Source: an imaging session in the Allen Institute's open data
# A missing picture moves some inhibitory cells up at rest and down on the run

This mouse was meant to lick for water whenever a flashing picture changed. It did so for 2 of 345 changes. It spent the hour alternately running hard and standing still while the pictures continued, and so provided an unplanned experiment: the same stimuli in two bodily states, almost free of licking and reward.

The inhibitory neurons of its visual cortex treated the two states very differently. When a picture was left out of the sequence, nearly one cell in five became more active if the mouse was standing and less active if it was running. These responses resemble signals of surprise, but they were largely the first second of what each cell did in front of any blank screen. The cells also depended on the recent past. A run after a rest drove them harder than a run after other runs, and a small group built up its activity for about ten seconds after the mouse stopped.

## The circuit and the experiment

Cortical inhibition is divided among several families of cells. Parvalbumin (PV) cells restrain the cell bodies of excitatory neurons, and somatostatin (SST) cells restrain their dendrites. VIP cells, common in the upper layers, inhibit SST cells and are inhibited by them in return. Layer 1, at the surface, holds further types such as neurogliaform cells. Earlier work shows that running can raise the activity of PV, SST and VIP cells alike, in a way that depends on what the animal is seeing (Pakan et al., 2016, eLife).

Here the calcium indicator jGCaMP8s labelled inhibitory cells of all families in a five-month-old male. A two-photon microscope followed 495 of them in primary visual cortex, about 11 times a second, at eight depths from 37 to 303 µm in a column 400 µm wide. The label does not distinguish the families, so every cell identity suggested below is a guess. Activity is given as fluorescence above a cell's baseline, in percent, and differences as percentage points.

Eight natural pictures were shown for a quarter of a second each, with half a second of grey between flashes. One picture repeated several times before another replaced it, and 179 flashes were omitted. By the protocol, these pictures were a second set, introduced after training and no longer entirely new. Five minutes of grey screen preceded and followed the hour of pictures, and a repeated film clip ended the session. No pupil or eye measurements were available.

## Changes reached the cortex and the legs

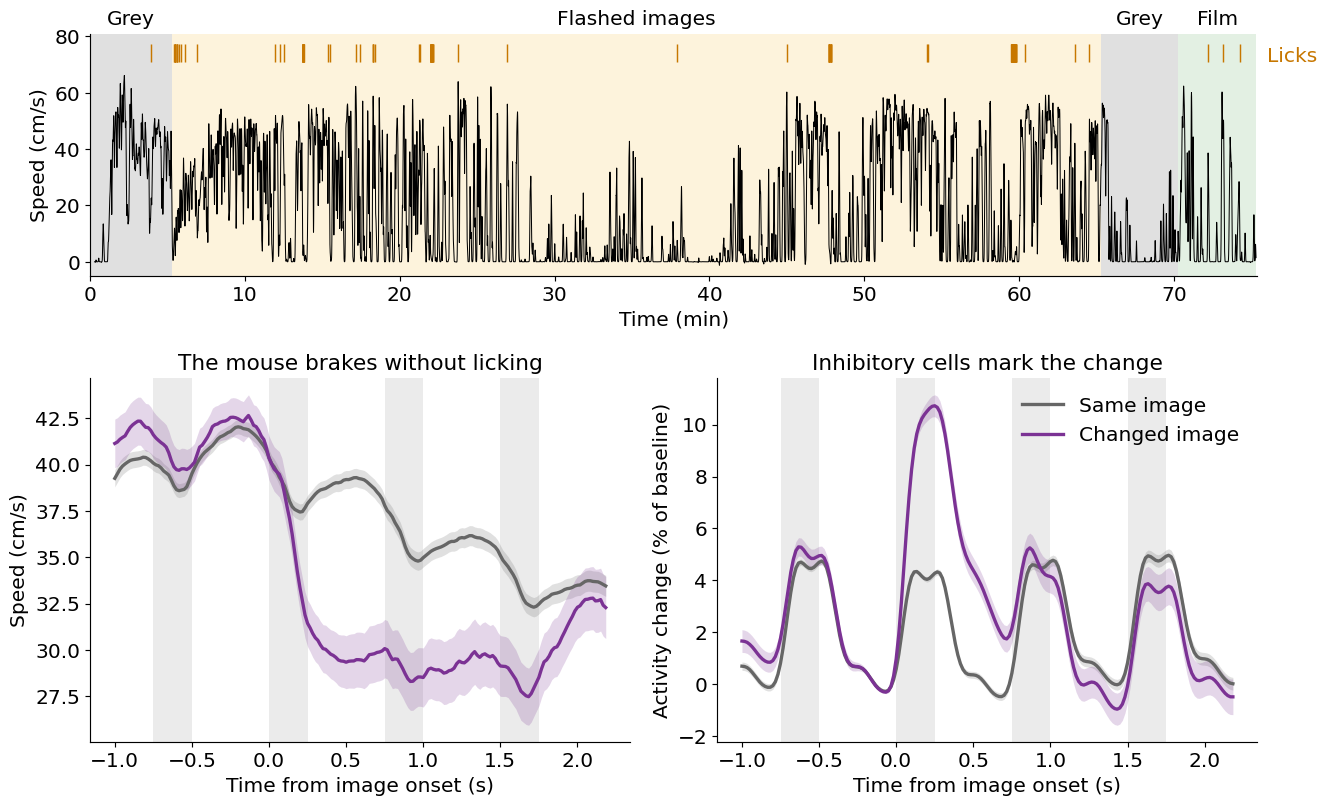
The mouse ran for 53% of the hour, typically at 39 cm/s. It received five free drops of water at the start and was rewarded for both correct licks, and the recording does not reveal why it hardly tried. Its cortex kept registering the changes. Activity rose within about a tenth of a second at every depth, by 9.6 points for a changed picture and 3.9 for a repeated one. Changes evoked the larger response in 81% of cells and the smaller in 2%. The likely cause is that a new picture arrives through pathways that repetition has not yet weakened.

The mouse itself also registered them. On 152 changes that came while it was running, with no lick nearby, it slowed by 11.6 cm/s, against 2.7 cm/s after repeats. The speeds separated about 170 ms after the picture appeared. In this session, a missed change was therefore often a change that had been seen.

Some pictures caused almost no extra braking, while one caused 26 cm/s. The pictures that slowed the mouse most also evoked the largest change responses when it stood still (r = 0.86 across eight pictures). But that relation was weaker and unreliable for responses during running, and larger single-trial responses did not bring harder braking. Braking could be a reflex to a salient event or a remnant of stopping to drink. Nothing here shows that these cells command it.

## The sign of an omission response depends on depth and running

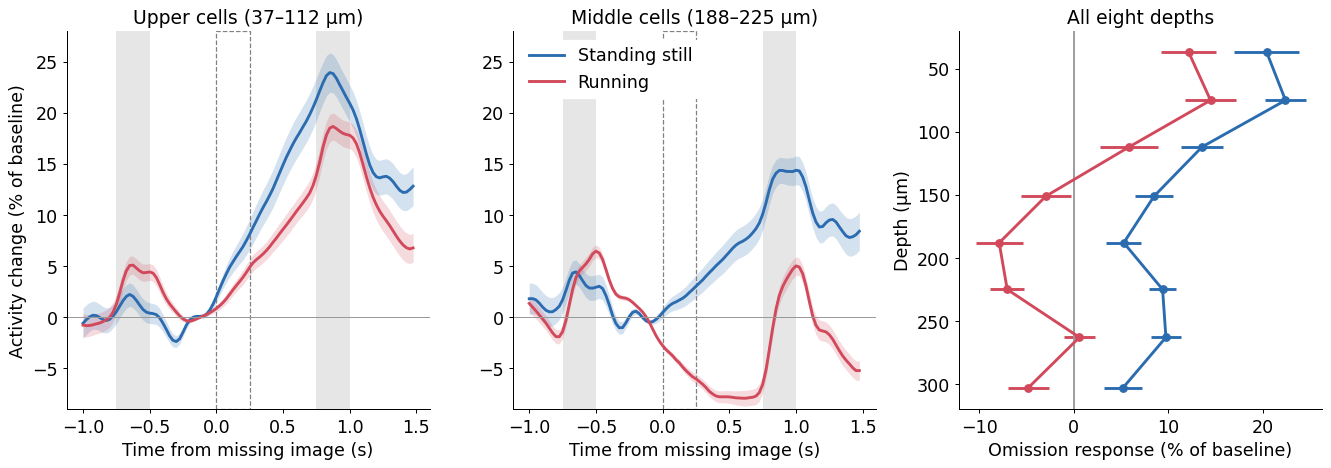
During an omission, 263 cells became more active and 126 less active. The 182 upper cells, at 37–112 µm, climbed steadily through the gap until the next picture arrived. Relative to an ordinary flash cycle they gained 19 points when the mouse stood still and 11 when it ran. Such ramps are known from VIP cells viewing familiar pictures (Garrett et al., 2020, eLife).

The 138 middle cells, at 188–225 µm, did something less expected. They rose by 8 points in the standing mouse and fell by 7 in the running mouse. Averaged over both states, they would have seemed almost indifferent to omissions. Their activity fell in 48 of 52 omissions during running and rose in 35 of 46 during stillness.

Across all depths, 167 cells rose in both states and 59 fell in both. Another 89, or 18% of the population, rose during stillness and fell during running. Only one cell did the opposite. Half of the reversing cells lay in the middle band, though some occurred at every depth. Cells picked as reversing on half of the omissions kept both signs on the other half in about 98% of cases.

The reversal was present early and late in the hour. It was not caused by the mouse slowing in the gap, because middle cells still fell by 7 points on the 23 omissions with no slowing. The size of the fall is less certain than its sign: it was only 2 points before the glow of surrounding fibres was subtracted. Without that subtraction, reversing cells were even more numerous, but only 17 cells fell in both states. Nor is depth a simple gradient, since cells at 263 µm showed no net fall during running.

A plausible mechanism is that each flash delivers both brief excitation and longer suppression, and that running shifts the balance. Reversing cells responded to an ordinary flash with 4.5 points during running and less than half as much during stillness. In a running mouse, an omission would mainly withdraw their excitation. In a standing mouse, it would mainly lift their suppression. Models of interacting inhibitory families produce related reversals of sign (Garcia del Molino et al., 2017, eLife), but the synaptic inputs were not measured here.

## An omission is mostly the beginning of a blank screen

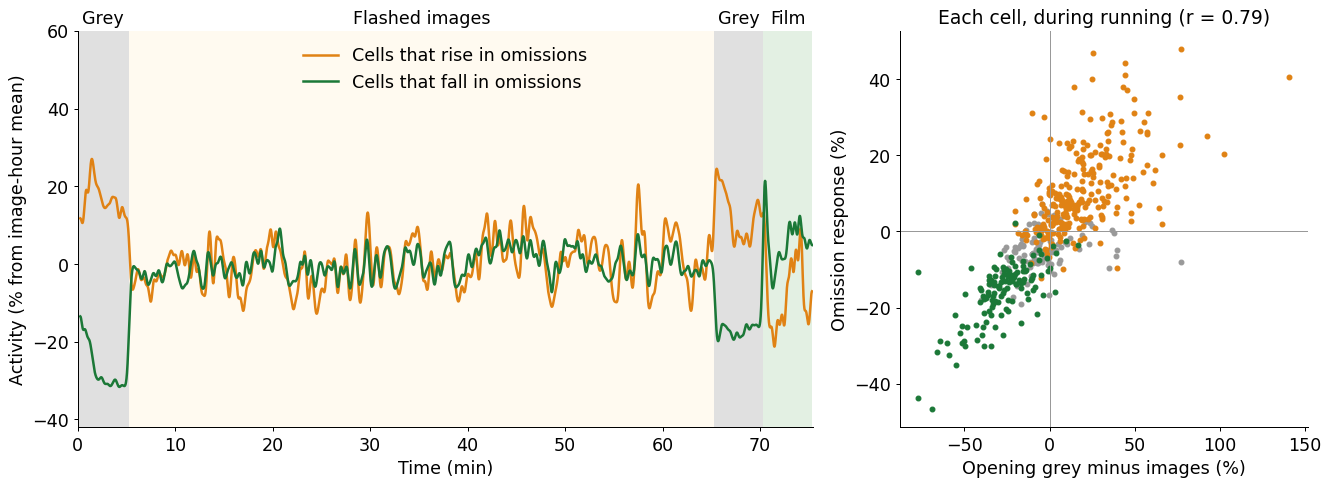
A cell that signals a violated expectation should fall quiet once no picture is expected. The cells that rose in omissions did not. They stayed active throughout both five-minute grey periods, including the one before the day's first flash.

In the standing mouse, an omission raised these cells by 16% of their average fluorescence, and by about 20% at the peak of the ramp. The closing grey period held them 20% higher than the flashes did, and still 18% higher in its last two minutes. An omission thus brought them, on average, only to about their ordinary blank-screen level. The film, which leaves no gaps, pushed 92% of them below that level.

Cell by cell, the preference for the opening grey screen over the flashes predicted the omission response, with a correlation of 0.79 during running. The relation held within every depth (0.62 to 0.92) and also during stillness, using the closing grey period (0.67). Even the reversal reappeared. Sustained grey left the reversing cells 14% more active than flashes did in the standing mouse, and 12% less active in the running mouse, although that fall came from the opening period, which held most of the running.

The simplest account is that pictures hold one set of inhibitory cells down and another set up, and that both relax toward their blank-screen levels whenever pictures stop. This fits the known contrast preferences of VIP cells, which high contrast often suppresses, and SST cells, which it drives (Millman et al., 2020, eLife). It does not exclude a smaller contribution from expectation. The mouse's speed began to dip just before each flash, which could be anticipation or a late reaction to the previous flash, and the session contained no irregular sequence for comparison.

## Recent running weakens the response to running

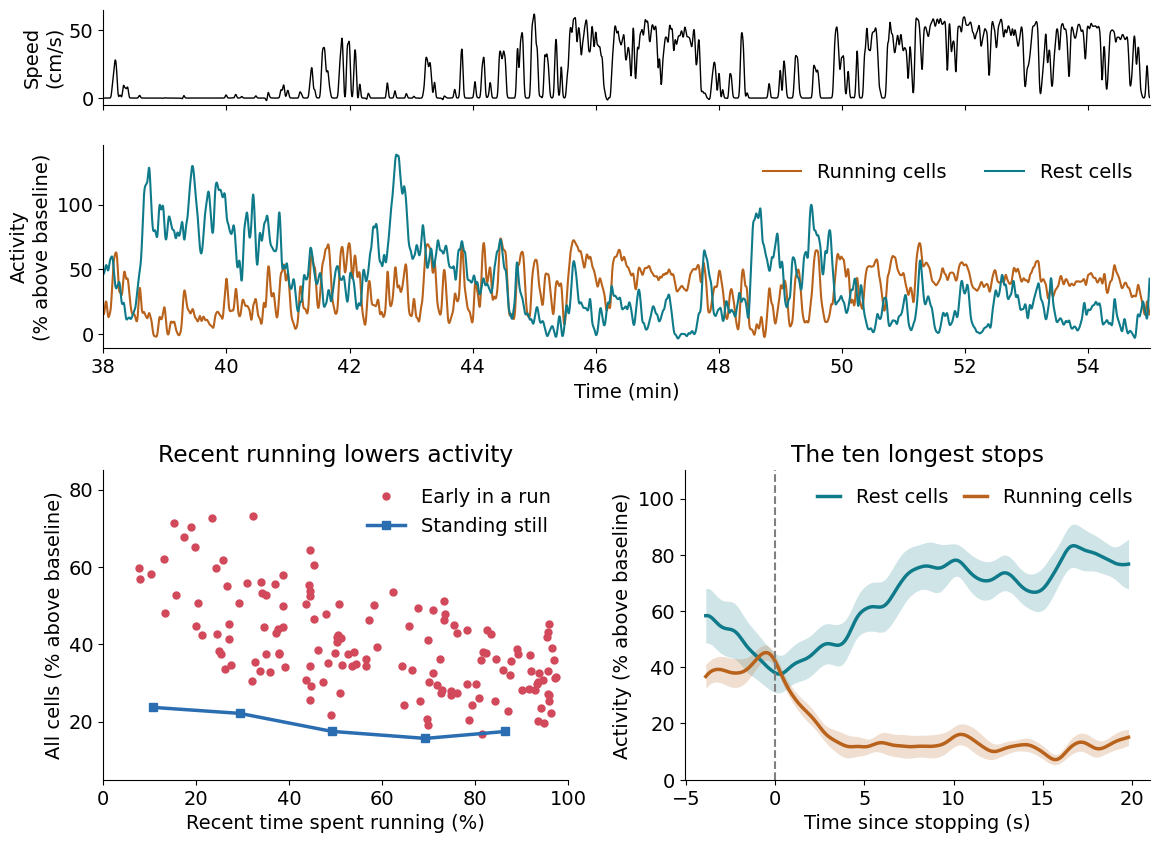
Running raised the activity of 86% of cells and lowered it in 7%, once recent history was allowed for. Yet the speed of a run said little about how strongly it recruited the population. Across 145 runs, activity in the first few seconds was unrelated to speed (rank correlation −0.01). It depended strongly on how much the mouse had run in roughly the preceding half minute (−0.66).

Runs that followed mostly rest lifted the population to 52% above baseline. Runs that followed mostly running, typically after a pause of under a second, reached only 31%, although they were slightly faster. The same history lowered activity in the standing mouse too, from 23% to 16%, so the step from standing to running was a little under twice as large after rest. Activity also sagged within long runs, from 40% to 35% by 15–20 seconds, at an unchanged 43 cm/s.

Present speed and slow drift accounted for 33% of the variance of population activity in held-out stretches. Adding a fading memory of running raised this to 50%, and the best memory lasted 30–60 seconds. Upcoming running added nothing further. Past running depressed 59% of cells and raised only a few percent. Much of this population therefore behaves as if reporting that the animal is more active than it has lately been.

Neuromodulators could supply such a signal. Noradrenergic axons in cortex are active as walking starts and then fade, while cholinergic axons stay active (Reimer et al., 2016, Nature Communications). Slow adaptation within the interneurons could do the same, as could a slow state of arousal that follows running. The effect appeared in the opening grey period and the film, but not in the closing grey period, when the mouse ran little.

Blood is another rival, because changes in vessels alter measured fluorescence (Yogesh et al., 2025, eLife), and the surrounding fibres showed a similar slow dimming. However, each cell's degree of fading repeated between the two half hours (r = 0.80) and was unrelated to that of its nearest neighbour (−0.05). The 59 cells that always fell in omissions typically began a run just as strongly after running as after rest, although they did sag within long runs. A shadow cast over the tissue is unlikely to pick out individual cells this way, but it could add to the average.

## A few cells build up during rest

While 287 cells strongly and consistently preferred running, 25 cells, or 5%, strongly preferred stillness. The two groups kept different time. After a stop, the running cells dropped from 45% above baseline to 18% within two to five seconds. The rest cells barely reacted to the stop itself. In the ten stops that lasted over twenty seconds, they stood at 40% in the first two seconds and climbed to 70% at five to ten seconds. They then levelled off, averaging 78% beyond twenty seconds. They rose in all ten stops, nine of which fell in one quiet spell in the middle of the hour.

Seventeen of them lay at 37–151 µm and eight at 263–303 µm, with none between. The upper ones depended less on present speed than on how much the mouse had run recently. Even in the standing mouse, they averaged 82% after mostly rest and 28% after mostly running. All 25 dimmed during running while the fibres around them brightened, so their signal is not borrowed from the background.

Work that matched activity to gene expression found several inhibitory types that favour quiet states, including some neurogliaform cells, a superficial VIP type and PV basket cells. Such types express more inhibitory acetylcholine receptors (Bugeon et al., 2022, Nature). One guess is that the upper rest cells are neurogliaform cells, gradually released as acetylcholine declines. Whatever their identity, the cortex two seconds after a stop has a different mixture of inhibition from the cortex ten seconds after it.

## Twenty cells reveal the state, and eighty the picture

Twenty randomly chosen cells told running from stillness with 91% accuracy on held-out data. The same number identified which of the eight pictures was being repeated 55% of the time, where guessing gives 12.5%. Accuracy reached 78% with 40 cells, 93% with 80 and over 99% with the whole population. Although more than 80% of cells had a detectable picture preference, picture identity explained only about 6% of the flash-to-flash variance in a typical cell. Weak preferences are what one would expect of cells that pool input from many differently tuned excitatory neighbours.

Much of this signal outlasted the flash. Late in the grey gap, twenty cells still identified the picture 49% of the time, which could reflect lingering firing or merely the slowness of calcium. The fresh rise at each flash, taken alone, gave 33% with twenty cells and 90% with all of them.

The cells that fell in omissions were the better witnesses. The activity of twenty of them identified the picture 75% of the time, against 45% for twenty cells that rose.

Running improved the accuracy of twenty random cells from 48% to 60%, and the advantage held in every fifth of the hour. Differences between pictures grew by about a third while variability grew by only about 15%. Running also partly rearranged preferences. A typical cell's flash responses to the eight pictures repeated well within running (r = 0.83) or within stillness (0.75), but less well across the two (0.48). The shift between excitation and suppression proposed above could cause this. So could a change in gaze or pupil size, which would alter the image on the retina. The population's signature of each picture nevertheless survived. A readout of all cells, fitted only to running, still scored 95% during stillness.

## Two groups fluctuate largely apart

Beyond the effects of pictures and running, cells waxed and waned together from flash to flash. The average pair correlated at 0.18 during stillness and 0.13 during running, against zero for time-shifted traces. Distance mattered little. During stillness, cells within 50 µm of each other correlated at 0.23, and cells over 300 µm apart at the same depth still correlated at 0.19.

Behaviour in omissions mattered much more, even on flashes well away from any omission. During stillness, cells that always rose in omissions correlated with one another at 0.30, and cells that always fell at 0.20. Between the two groups the correlation was 0.01. With the shared glow of surrounding fibres left in, it was 0.19, still well below the 0.33–0.38 within groups, so the separation is firmer than the near-zero value. The reversing cells sided with the rising group (0.23) and hardly at all with the falling group (0.05).

Running halved the correlations among middle cells, from about 0.24 to 0.12, but did not reduce those among upper cells. The lower values during running appeared only once speed, recent running and slow drift were allowed for.

The two groups probably draw on different inputs. One plausibly shares a broad arousal signal and includes VIP and layer 1 cells. The other plausibly follows local visual excitation and includes SST cells. Strong mutual inhibition on its own would make them anticorrelated, and they were barely so even during running (weaker than −0.1). If these are the opposing families, either their antagonism is weak at this timescale, or common excitation cancels it.

## What one mouse can show

These results come from one column of cortex in one animal that was not performing its task, and the proportions may differ in a mouse that is. Calcium signals are also an indirect measure of spiking, and the excitatory cells that receive this inhibition were not recorded.

Within those limits, an inhibitory cell's response to a missing picture was largely predictable from its response to a long blank screen in the same bodily state. That state had a fast part, set by whether the mouse was running, and a slow part spanning the previous half minute or more. Identifying these cells by their genes would show whether the reversing cells and the rest cells are distinct types or the ends of a continuum.

